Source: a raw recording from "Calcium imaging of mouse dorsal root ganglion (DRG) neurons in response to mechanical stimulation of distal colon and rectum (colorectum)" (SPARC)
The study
The authors removed mouse colorectum with its spinal nerves and attached dorsal root ganglia (DRGs, T12 to S1), kept them in 32–34°C Krebs solution, and imaged sensory neurons while the colorectum was stimulated mechanically (distension, mucosal shear) or chemically. The aim was to characterise colorectal afferents and locate them among the ganglia.

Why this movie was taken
It is one of many recordings, not chosen for what it shows, and may be uneventful. It films the L1 DRG of mouse 20200901 (saline group), live ex vivo, widefield. VGLUT2 neurons express GCaMP6f (brighter when calcium rises); only a small share of a ganglion's neurons serve the colon. The stimulus, read from the file name, is graded colorectal distension (15 to 60 mmHg steps); onset times are not recorded. Left: fluorescence as deposited, reduced in size. Right: same field, aligned, each spot's rise over baseline relative to its surroundings (black none, white 4%), lightly smoothed in space and time; it hides field-wide changes, and focus shifts, movement or debris can light it up. Rings or crescents during tissue shifts are probably dust. 175 frames, one in 7 of 1225, so brief events can be missed. No time stamps; complete recordings of the series last about 30–35 s. Scale not recorded.

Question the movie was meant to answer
Do any neurons in this ganglion change calcium during colorectal distension, and if so which, when and how?

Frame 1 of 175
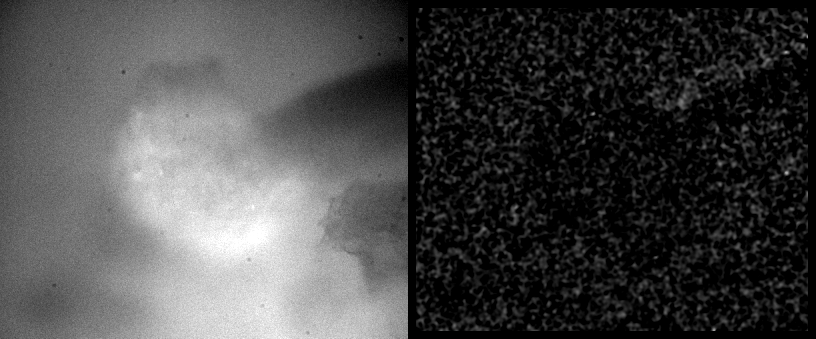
The L1 dorsal root ganglion houses the cell bodies of sensory neurons whose axons run out to the periphery and back into the spinal cord. A few of them probably reach the colorectum through the lumbar splanchnic route, while most L1 neurons serve skin, muscle and other targets. In colonic afferents generally, stretching the gut wall opens mechanically gated channels at the endings; if the depolarisation reaches threshold, spikes travel to the ganglion and invade the soma, where voltage-gated calcium channels open and GCaMP6f brightens. Low-threshold afferents would be expected to join at the gentle pressure steps and high-threshold ones, often considered nociceptive, only at the stronger steps.

For now the ganglion appears to be at rest. It forms a bright rounded mass, its glow the summed resting fluorescence of many VGLUT2 neurons plus out-of-focus tissue light. A few brighter points along one flank are probably single somata near the surface, with more indicator or higher resting calcium; brightness alone does not make them active. The rise map shows only fine-grained noise over the ganglion, with no soma-sized spot standing out. The faint patch beside the dark wedge at the ganglion's edge probably reflects slight movement there. Whether distension has begun cannot be told.

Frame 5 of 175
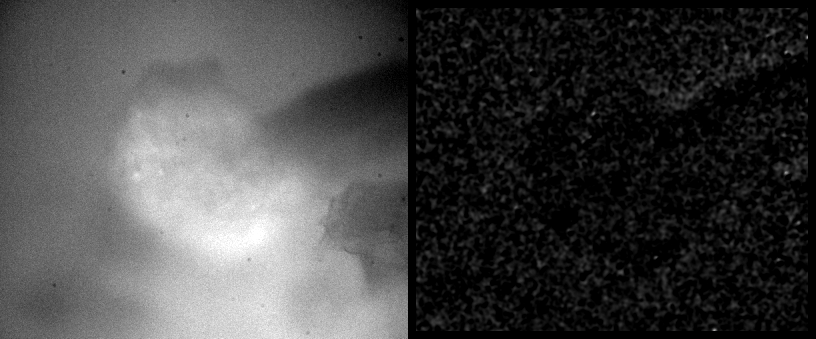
The ganglion's neurons stay quiet over this interval, which is probably a little under a second. No soma-sized patch rises above the noise in the ganglion, and the brighter somata along its flank keep their resting glow. GCaMP6f generally brightens within a few hundred milliseconds of a spike burst, so a strong, sustained discharge in a superficial neuron should have begun to show. A single spike, or firing in a deep cell blurred by scattered light, could still be missed. Either distension has not started, or the pressure has not yet recruited any visible L1 afferent; these frames cannot separate the two.

The faint band persists along the edge of the dark wedge instead of filling a rounded cell, which supports the earlier reading of slight movement there. The tiny speck over the ganglion's upper part coincides with a dark dust grain and is far smaller than a soma, so it is probably not a neuron.

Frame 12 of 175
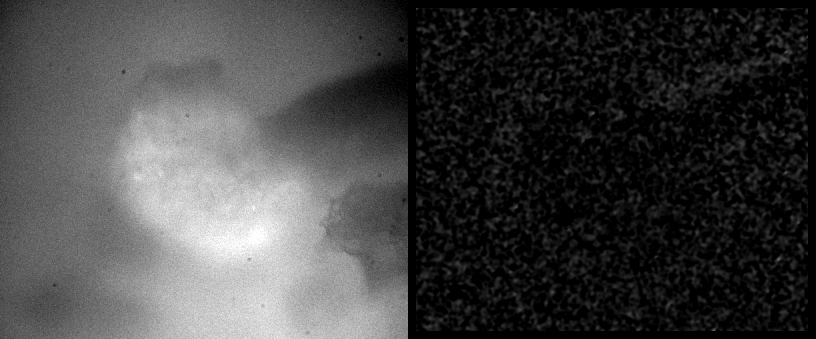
The ganglion's sensory neurons remain quiet for what is probably another second or so, although the ganglion itself moves. Around frame 8 the tissue slides, against the fixed dust, by a small fraction of a soma's width within two or three frames, and then stays displaced. Filling of the gut could do this by pulling on the attached nerves, as a first gentle pressure step would; settling of the preparation could too. No soma-sized patch rises out of the noise. The interval is long enough for GCaMP6f to build up in a soma firing repeatedly, so sustained discharge in a superficial, in-focus afferent now looks unlikely. It says little about deep cells or isolated spikes, and any L1 colonic afferents may simply not have been pushed to threshold.

The brighter somata along the flank look slightly softer without gaining signal on the rise map, more like this small shift than a fall in calcium. The band beside the dark wedge persists but wavers in strength and shape between neighbouring frames, and the speck over the ganglion fades into the noise. Neither behaves like a neuron's calcium transient, which fits movement and dust.

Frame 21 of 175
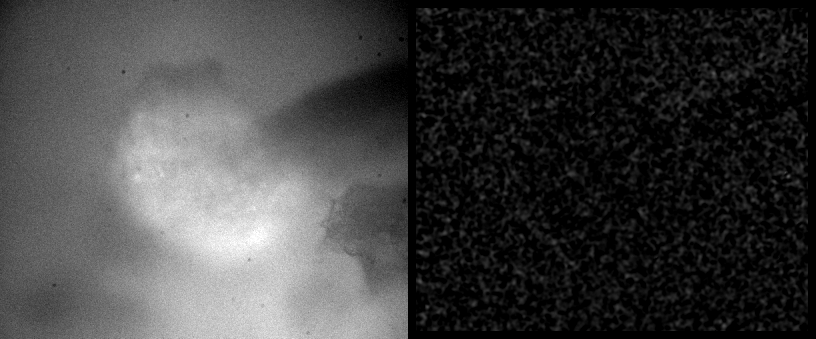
The ganglion's neurons stay at their resting calcium level for what is probably another one and a half to two seconds. No soma-sized patch rises above the noise anywhere over the ganglion, and the brighter somata on its flank hold their glow without gaining on the rise map. Meanwhile the ganglion keeps the small displacement it took near frame 8 instead of springing back, which a steady pull along the nerves from a lightly filled gut would explain. If this recording runs at the usual length, about four seconds have passed without a visible recruited afferent. That would fit a gentle first pressure step that reaches no visible L1 colonic neuron so far, or a baseline in which the tissue has merely settled. A neuron firing steadily since the start could also be missed, because its raised calcium might be counted as its baseline.

The band beside the dark wedge is a little weaker than before but still flickers along the edge, as expected of slight tissue movement. The tiny paired specks outside the ganglion, near the ragged dark tissue, recur in place and are far too small to be somata, so they are probably dust.

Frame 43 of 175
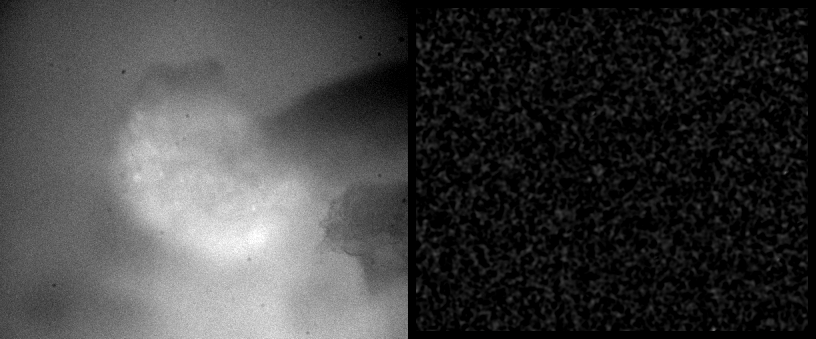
One sensory neuron in the ganglion's lower flank is probably firing in two bouts. A rounded, soma-sized rise appears from about frame 26, reaches roughly 2% above its surroundings by frame 30, falls to about half by frames 34–36, climbs again in the same place to a second peak near frame 39, and is fading into the noise by the current frame. At about 0.2 s per frame the bouts last some one and a half seconds and one second. GCaMP6f often decays over several hundred milliseconds, so two spike bursts with a pause, or continued weaker firing between them, would fit. The soft-edged rise, with no distinct soma in the raw fluorescence, suggests a cell below focus, its signal diluted by ganglion glow.

The ganglion slides back near frame 32 and is displaced again near frame 40. If these shifts mark gut pressure being released and reapplied, the neuron began firing more than three seconds into the first gentle step and outlasted its release, so it is not simply following pressure. A muscle contraction, slow recruitment or spontaneous firing would all fit. Movement is a poor explanation for the rise itself, which starts while the tissue is holding still and survives its return. The pinpoint over the upper ganglion again matches the dust grain, and the brighter somata show no rise.

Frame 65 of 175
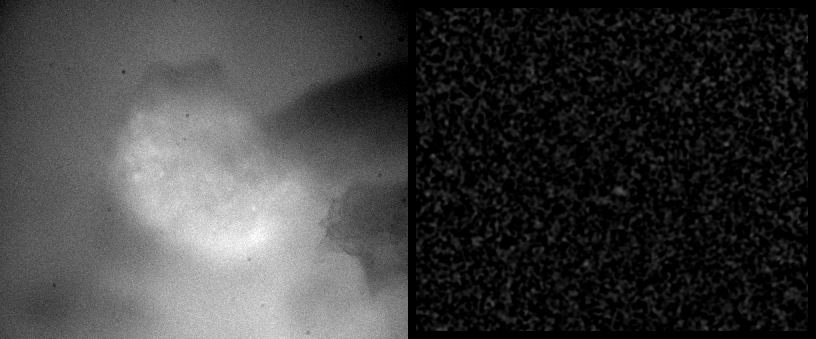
A sensory neuron in the middle of the ganglion has probably begun sustained firing. A compact, roughly soma-sized rise is absent at first, starts near frame 45, builds over about two to three seconds to some 2% above its surroundings near frame 60, and is still present now. Noise would not persist like that, and GCaMP6f would have faded had a single brief burst caused it, so repeated spikes are probably still bringing calcium into the soma. The small, diffuse signal suggests a cell below focus.

The ganglion has been displaced a second time throughout this period, nearly twice as far as the first, and slides back only as the interval ends. If this is the nerve being pulled by a second, higher pressure step, the neuron is recruited about one second into it, having been silent in the first. In the same kind of preparation, high-threshold muscular afferents stay silent at 15 mmHg and respond from 30 mmHg upward (PMC6513768), which would fit; spontaneous firing remains possible. A creeping shift could contribute to the spot, but it is still there when the tissue returns, and the brighter somata do not rise with it. The lower-flank neuron is quiet. Short streaks along the ganglion's lower edge come and go with the movement.

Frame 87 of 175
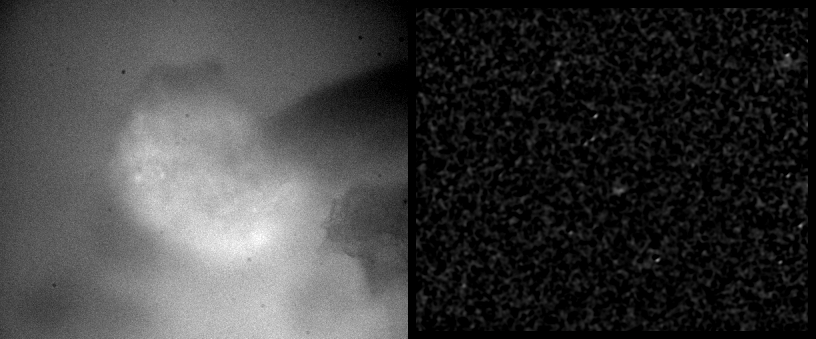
The neuron in the middle of the ganglion keeps firing, probably without a full pause. Its soma-sized rise sags moderately near frames 63–70 but stays well above the noise, recovers by about frame 72, and then holds a plateau to the current frame, some three seconds later. Roughly four more seconds of raised calcium need continued spiking, so a tonic discharge of varying rate fits better than isolated bursts.

The ganglion slid back to its reference position near frame 65, rested there for about a second and a half, and near frame 73 was displaced a third time, farther than before. Each displacement has been larger than the last, which is how an organ distended in rising pressure steps would pull on its nerves; this is an inference, as no pressure is recorded. On that reading the neuron's sag falls around the release and its recovery around the next step, as expected of a distension-sensitive afferent, although it never returns to rest between them. Its signal does not jump when the tissue jumps, so movement is an unlikely source. The dust pinpoints strengthen as the tissue shifts. The lower-flank neuron shows at most a faint flicker near frame 80, too weak to count, and no other soma clearly joins.

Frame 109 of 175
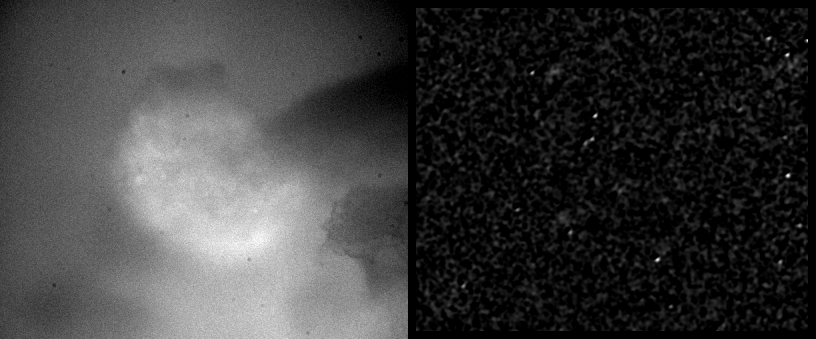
The lower-flank neuron fires again, now for about three seconds. A rounded, soma-sized rise of about 2% over its surroundings emerges near frame 94 in the same place as the earlier bouts, holds a plateau through frame 106 and then weakens. Recurrence at one fixed, soma-sized place makes real activity there much more credible. It begins while the tissue is still held in its third displacement and continues through frames 98–105, when the ganglion is back at its reference position, so movement is a poor explanation. As in its first period of activity, it starts late in a hold and outlasts the release, but it skipped the second hold, so it does not simply follow stretch. A gut contraction, or spontaneous bouts, would fit as well.

The central neuron peaks near frame 90, stays clearly raised through the release, and falls to about half by the end. For some two seconds both cells are therefore active together. Their different timing could reflect different thresholds or endings, or independent spontaneous firing.

A smaller spot at the ganglion's upper edge flickers for over a second, too faint to call a neuron. The dust pinpoints return strongly near frame 106 as the ganglion is displaced a fourth time, the farthest yet, and blur may exaggerate both fades.

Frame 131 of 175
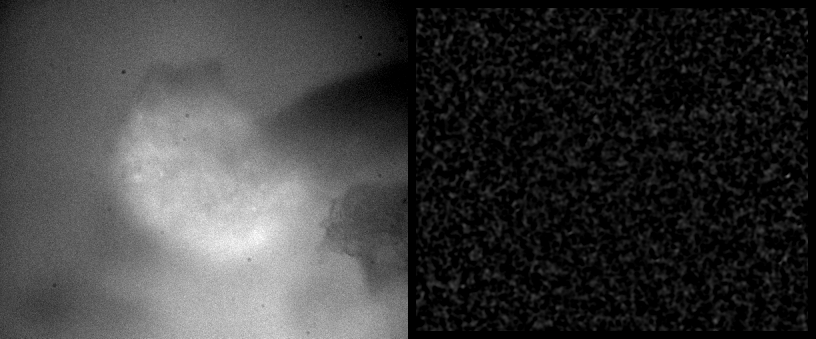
Both neurons wind down together, and by the current frame the ganglion is back near its resting calcium level. The lower-flank and central rises are both still detectable, at about half their peaks, near frames 112–116. They thin out over the next two to three seconds and are lost by about frame 130, the central cell no earlier than the other. GCaMP6f alone would have decayed faster than this, so firing probably tapered off rather than stopping at once. No other soma takes over.

The ganglion holds its fourth and largest displacement through almost all of this interval, apart from brief jumps of the image, and snaps back to its reference position at frame 131, where nearly all the dust pinpoints vanish. If the displacement is the pull of the strongest pressure step, both cells fade while the gut is still stretched. Adaptation would explain that, and in other work mesenteric afferents, common in the splanchnic supply, often adapt rapidly to distension (PMC6288476). An afferent coding pressure steadily should instead have peaked here. Spontaneous bouts that ended fit too, and blur while the tissue is displaced may have hastened the fade. The final quiet is more trustworthy, because with alignment restored no soma stands out.

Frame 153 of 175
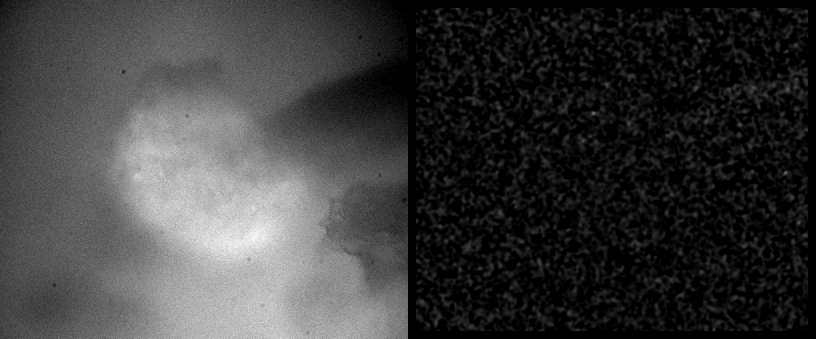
The ganglion's neurons stay at their resting calcium level for what is probably another four seconds. Neither the central nor the lower-flank neuron returns, and no other soma-sized patch holds above the noise. Dust pinpoints are few and faint, and the tissue stays at its reference position without another displacement, so this silence is less likely than the earlier fades to be a product of blur.

If the four growing displacements were the four pressure steps, the series is now over and the gut is at rest. Continued silence is then what colonic afferents would be expected to show, and the central neuron's single long period of activity falls between the second step and the end of the fourth. The lower-flank neuron, active in two separate periods, is also silent now that nothing is pulling on the tissue, but its pauses were almost as long before, so this says less about it. Spontaneous activity that simply ended fits as well, and a responsive cell could still lie too deep to see or in another ganglion.

A faint band re-forms beside the dark wedge and the bright somata soften slightly, suggesting slow drift rather than neuronal activity.

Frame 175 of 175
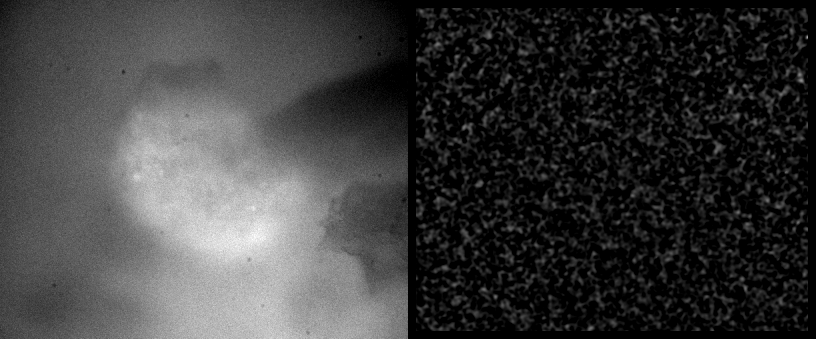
The ganglion ends the recording with its neurons near resting calcium and no clear late recruitment. Neither the central nor the lower-flank neuron returns, and the tissue stays at its reference position. A small spot at the ganglion's upper edge is visible for about two seconds (roughly frames 164–173), in the same place as the faint flicker seen while the lower-flank neuron was active. It might be a weak response in one more soma, but it is narrow and sits on the steep edge of the ganglion, where slight movement or drifting material could make it. In another recording of this ganglion a brighter spot beside the same edge slides along instead of staying put, as a soma would not. The final grain strengthens inside and outside the ganglion alike, so it is not neuronal, probably because smoothing has fewer frames to draw on.

Overall, this movie suggests activity in two L1 neurons, both weak: one in two separate periods, one in a single long period. The ganglion's four growing displacements probably mark the pressure steps. The central neuron begins in the second and is silent after the fourth; the lower-flank neuron keeps no fixed relation to them. Most superficial neurons show no response, as expected if few serve the colon. Deep cells could have been missed.

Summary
Colorectal afferents have endings in the gut wall and cell bodies in the DRGs. Stretch that drives spikes into the soma admits calcium, and GCaMP6f brightens. Times here assume about 0.2 s per frame (35 s in all). The L1 ganglion was displaced four times, each farther than the last (relative sizes about 1, 1.7, 2.7 and 4.1), in frames 8–32, 40–64, 73–97 and 106–130, and returned in between. The neurons looked quiet until about 5 s. A lower-flank neuron then rose about 2% over its surroundings in two bouts (frames 26–33 and 37–41, about 5–8 s). A neuron mid-ganglion began to rise near frame 45 (9 s), reached 2–3%, sagged near frames 63–70, peaked near frame 90 (18 s) and was lost by about frame 130 (26 s). The lower-flank neuron was active again, in the same place, from frame 94 to about 108 (19–22 s), then tapered off. No clear activity followed. Neither shows a distinct soma in the raw fluorescence, so both probably lie below focus.

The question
Two neurons probably changed calcium, one in the middle of the ganglion and one in the lower flank. Pressure was not recorded, but the displacements probably mark its steps: there are four, they grow, and a second recording of this ganglion at another depth shows them at the same frames with nearly the same sizes. The 25-frame holds would last about 5 s, as in the group's published protocol of 15, 30, 45 and 60 mmHg (PMC6513768). On that reading the central neuron was silent at the first step, joined about 1 s into the second and stopped by the end of the fourth. That resembles a high-threshold afferent, except that it stayed raised between steps and faded during the strongest. The lower-flank neuron started late in steps one and three and outlasted both, so it did not track pressure. Whether distension caused either is therefore not settled. In the second recording the central spot showed no response and the lower-flank spot at most a weak one around step three, although focus differed. Movement is an unlikely source, as neither rise jumps with the tissue. Most superficial neurons showed no response, but deep cells, single spikes and ganglion-wide changes could have been missed.

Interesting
1. The central neuron began with the second step and faded during the fourth. It could be a high-threshold afferent that adapts, or a spontaneously active cell that happened to overlap. Confidence is low to moderate, from one series. Repeated steps in random order at one fixed focus, with pressure logged, would separate these.

2. The lower-flank neuron fired in two periods, each starting about 4 s after a step began and continuing past its release, yet skipped steps two and four. Gut contraction could drive it, since muscular afferents also respond to contraction (PMC6288476), or it may burst spontaneously. Confidence is low. Filming gut motion alongside, then relaxing the muscle with nifedipine (checking that it spares the somatic calcium signal), would test this.

3. The ganglion moved with each step, more at each one. The distended gut probably tugs the nerves, and traction might itself excite neurons. Confidence that the shifts mark the steps is fairly high; that traction excites cells is a guess, and the poor match between shift size and firing argues against it. Pulling the nerve without distending the gut, and distending after cutting it, with a calcium-insensitive reference fluorophore, would test this.

